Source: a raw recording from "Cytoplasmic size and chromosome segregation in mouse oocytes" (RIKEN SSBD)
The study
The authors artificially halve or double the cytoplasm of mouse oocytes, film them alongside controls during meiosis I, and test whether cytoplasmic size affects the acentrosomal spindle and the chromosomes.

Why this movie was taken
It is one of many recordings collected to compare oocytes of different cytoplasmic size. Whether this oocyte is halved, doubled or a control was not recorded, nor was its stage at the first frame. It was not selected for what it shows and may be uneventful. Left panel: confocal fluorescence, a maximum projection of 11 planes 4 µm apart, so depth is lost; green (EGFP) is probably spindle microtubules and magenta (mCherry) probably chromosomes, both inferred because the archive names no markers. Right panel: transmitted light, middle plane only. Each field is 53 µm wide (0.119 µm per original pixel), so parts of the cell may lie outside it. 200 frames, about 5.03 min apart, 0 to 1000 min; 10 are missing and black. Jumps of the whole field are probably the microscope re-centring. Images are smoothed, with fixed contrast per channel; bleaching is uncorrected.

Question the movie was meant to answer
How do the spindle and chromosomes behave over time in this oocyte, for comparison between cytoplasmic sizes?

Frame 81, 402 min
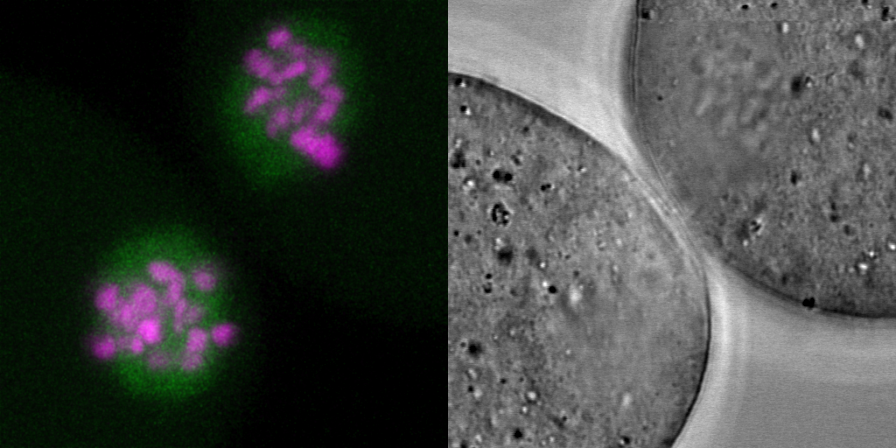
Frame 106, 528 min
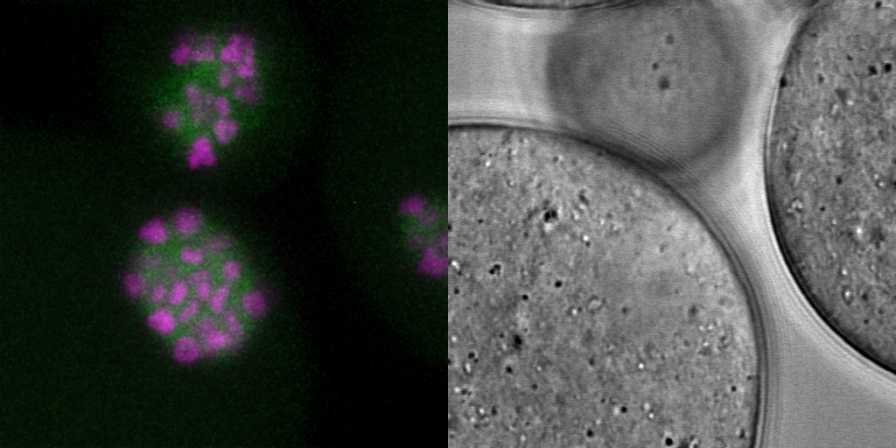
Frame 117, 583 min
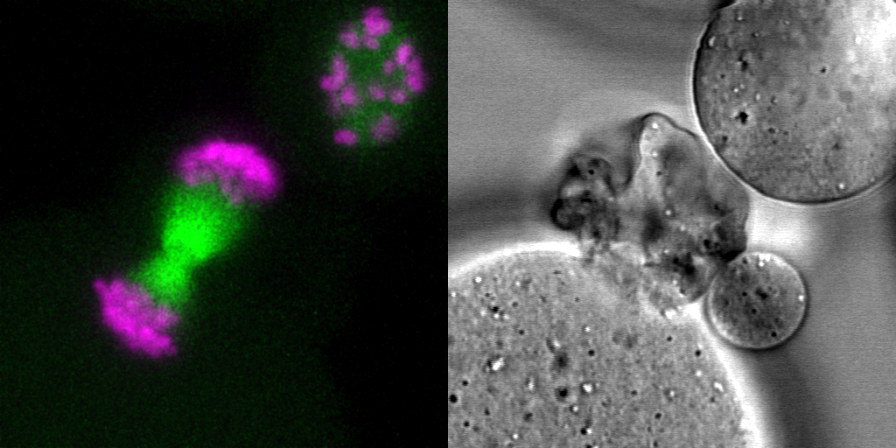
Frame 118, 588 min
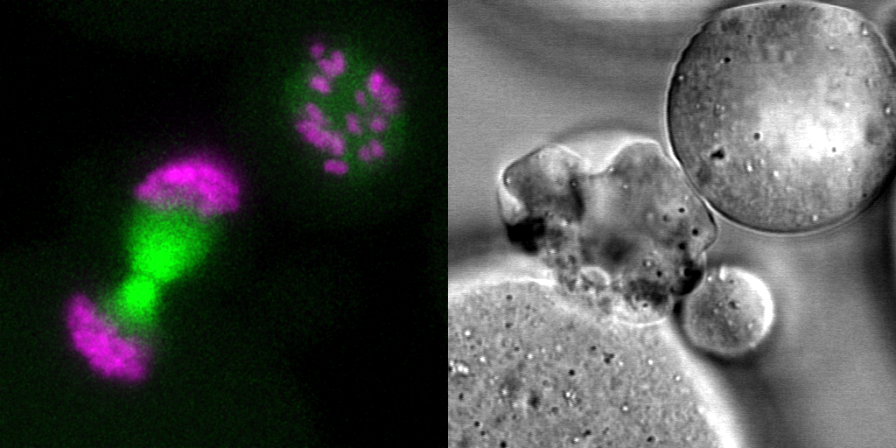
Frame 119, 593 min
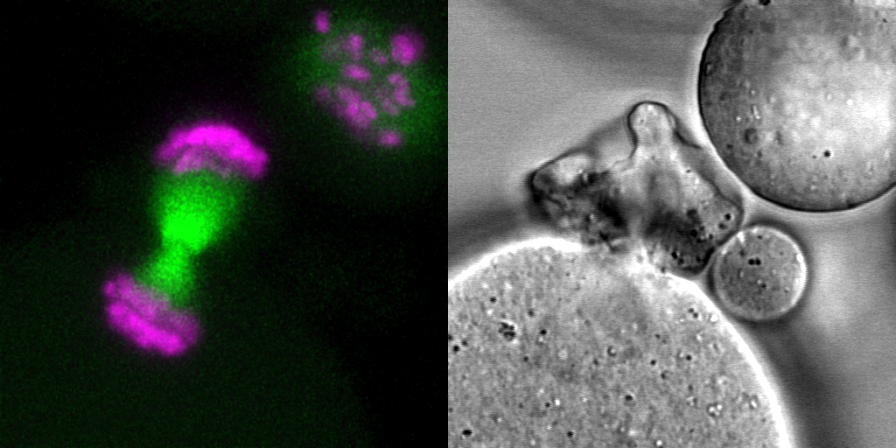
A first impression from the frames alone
The metaphase I spindle appears to lie parallel to the nearest cortex and swings to a radial direction only around anaphase onset. Seen: at 427, 452 and 482 min the plate is edge-on, and the spindle axis it implies runs roughly along the nearest cortex. At 528-543 min the array is face-on, so its axis is probably close to the optical axis, which near the cell's equator could also be along the surface. By 568 min the two sets lie on a line crossing the surface, with the outer set in the polar body. Known: mouse meiosis I spindles usually reach the cortex pole-first, while rotation from parallel to perpendicular is typical of meiosis II. Inference: in a probably small cell, the spindle may reach the cortex without a long directed migration, so it lacks a fixed orientation until anaphase forces rotate it. The notes describe tilting but not its relation to the cortex.

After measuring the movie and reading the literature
Egg-cell spindle lies sideways, then points outward
In flattened images of one mouse egg cell, the chromosome-separating spindle lay along the cell surface for much of its metaphase and pointed outward into the small discarded cell only after the chromosomes had begun to part; similar cases are already in print, and whether the spindle turned within the cell or the cell itself rolled is not settled here.

Two tests that this claim needs are missing. There is no depth information for the angle between spindle and cortex, and the control for whole-cell rolling failed in the decisive frames 109-112. What follows concerns projected images.

In most accounts the first meiotic spindle of a mouse oocyte reaches the surface pole-first, while lying parallel and then rotating typifies the second division. In this oocyte the edge-on metaphase spindle lies sideways: measured against a fitted outline, the green spindle is over 60 degrees from radial in 14 of 14 frames and the plate in 13 of 14. Measured against the local outline the result is weaker, 10 and 9 of 14. For the last half hour before onset the plate is face-on and the orientation unreadable, so a turn may have begun then. Separation starts between frames 108 and 109, with the two sets offset along the surface; a radial line with the outer set in the polar body is reached by 112-114, 5-20 minutes later.

The maximum projection, together with rolling, could produce this appearance: the polar body is seen over the cell at 112 and beside it at 113, and the projected depth changes by several micrometres. Rolling cannot alter a true angle to the cortex, but it can alter a projected one. I give a real reorientation in this cell about 0.65.

A second oocyte, Figure1C_2014_1_31_L5, is clearer. Its green axis is 64-83 degrees from radial in 19 of 19 metaphase frames, its sets still part along the surface in 3 of 3 frames after onset, the cortex indents beside the midzone, and the axis points outward by frame 97. That last step is read from the pictures, because the tangent measure fails once a polar body exists, as the plainly radial sets of the fourth movie show. So 2 of 2 readable cells agree; a third is ambiguous and a fourth lacks metaphase.

The cause is untested. No actin or force was imaged, and furrow-and-protrusion rotation is borrowed from meiosis II. The first reader's cause, a small cell, is not supported: the second oocyte has a radius near 38 um, against roughly 27-30 um here, though one counterexample is not a test of size.

The behaviour is already in print. PMC6168559 cites parallel metaphase I spindles rotating after anaphase and itself describes non-perpendicular anaphase I spindles escaping into a small polar body by protrusion. The source abstract does not mention orientation; its full text was unavailable. What is left is further instances, and an open question of frequency.

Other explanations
(1) Rolling or refocusing of the whole cell in the main movie. For: polar body over the cell at 112, beside it at 113; projected distance 10.3, 17, 1.6 um; moving neighbours. Against as sole cause: rigid rolling preserves the true spindle-to-cortex angle, so a truly parallel spindle could not become radial by it; but rolling does change PROJECTED angles. As a contributor about 0.6.
(2) Projection: one pole already faced a cortex above or below before onset. For: maximum projection, face-on spindle at 104-108. Together with rolling this could produce the whole appearance in the main cell without any turning relative to the cortex. Against: by eye the mid-plane edge lies close to the projected outline at 76-101 (gap not quantified), suggesting a near-equatorial spindle, and at 109 the sets part with a component along the cortex. Rival 1 plus 2 as the full explanation: about 0.3.
(3) Small cytoplasm as a necessary condition: about 0.1, because of other2.
(4) Measurement artefact in the metaphase angle: under 0.05 for the general sideways lie, since plate and green shape agree in the circle measure; individual frames are uncertain.

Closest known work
PMC6168559 (Nat Commun 2018; opened by passages): nearest. It cites Elbaz 2010 for metaphase I spindles parallel to the cortex that rotate through 90 deg following anaphase, calls that at odds with pole-first migration, and itself classifies untreated oocytes as perpendicular (under 10 deg) or non-perpendicular at anaphase I onset. It reports early furrowing at the near cortex (midzone distance 7.1 um, n = 14), and its Fig. 8f caption says cortical non-perpendicular spindles can give extreme asymmetry through migration and protrusion. Same: non-perpendicular meiosis I spindle, near-side furrow, small polar body. Different: it says most spindles are perpendicular, and cell size was not varied. Left as new: only further instances in this dataset.
PMC3179692 (opened by passages): parallel spindle, unilateral furrow and cap protrusion rotating it, meiosis II.
PMC8448345 (opened by passages): RhoA and Cdc42 in spindle rotation, meiosis II.
PMC6063951 (opened by passages): cortical and central spindle halves in meiosis I; no rotation passage found.
PMC7341875 (opened by passages): post-anaphase spindle migration; not orientation.
Elbaz 2010 not opened (not found).

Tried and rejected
Granule tracking as a rolling control: too few matches in 5-min steps, failed at 109-112; not run in other2. Circle fits at 108 and 110 caught the wrong outline and were discarded; at 81-89 the fitted radius swings from 29 to 47 um, so size there is unreliable. Late tangent angles of a check discarded, because they fail on the plainly radial case in other4. Plate angles of face-on frames (main 102-108, other3) discarded as undefined. other4 frames 10-14 are before plate formation. 'The swing occurs not before onset', in my first version, is withdrawn: 102-108 are blind. Small-cell cause not supported (other2).

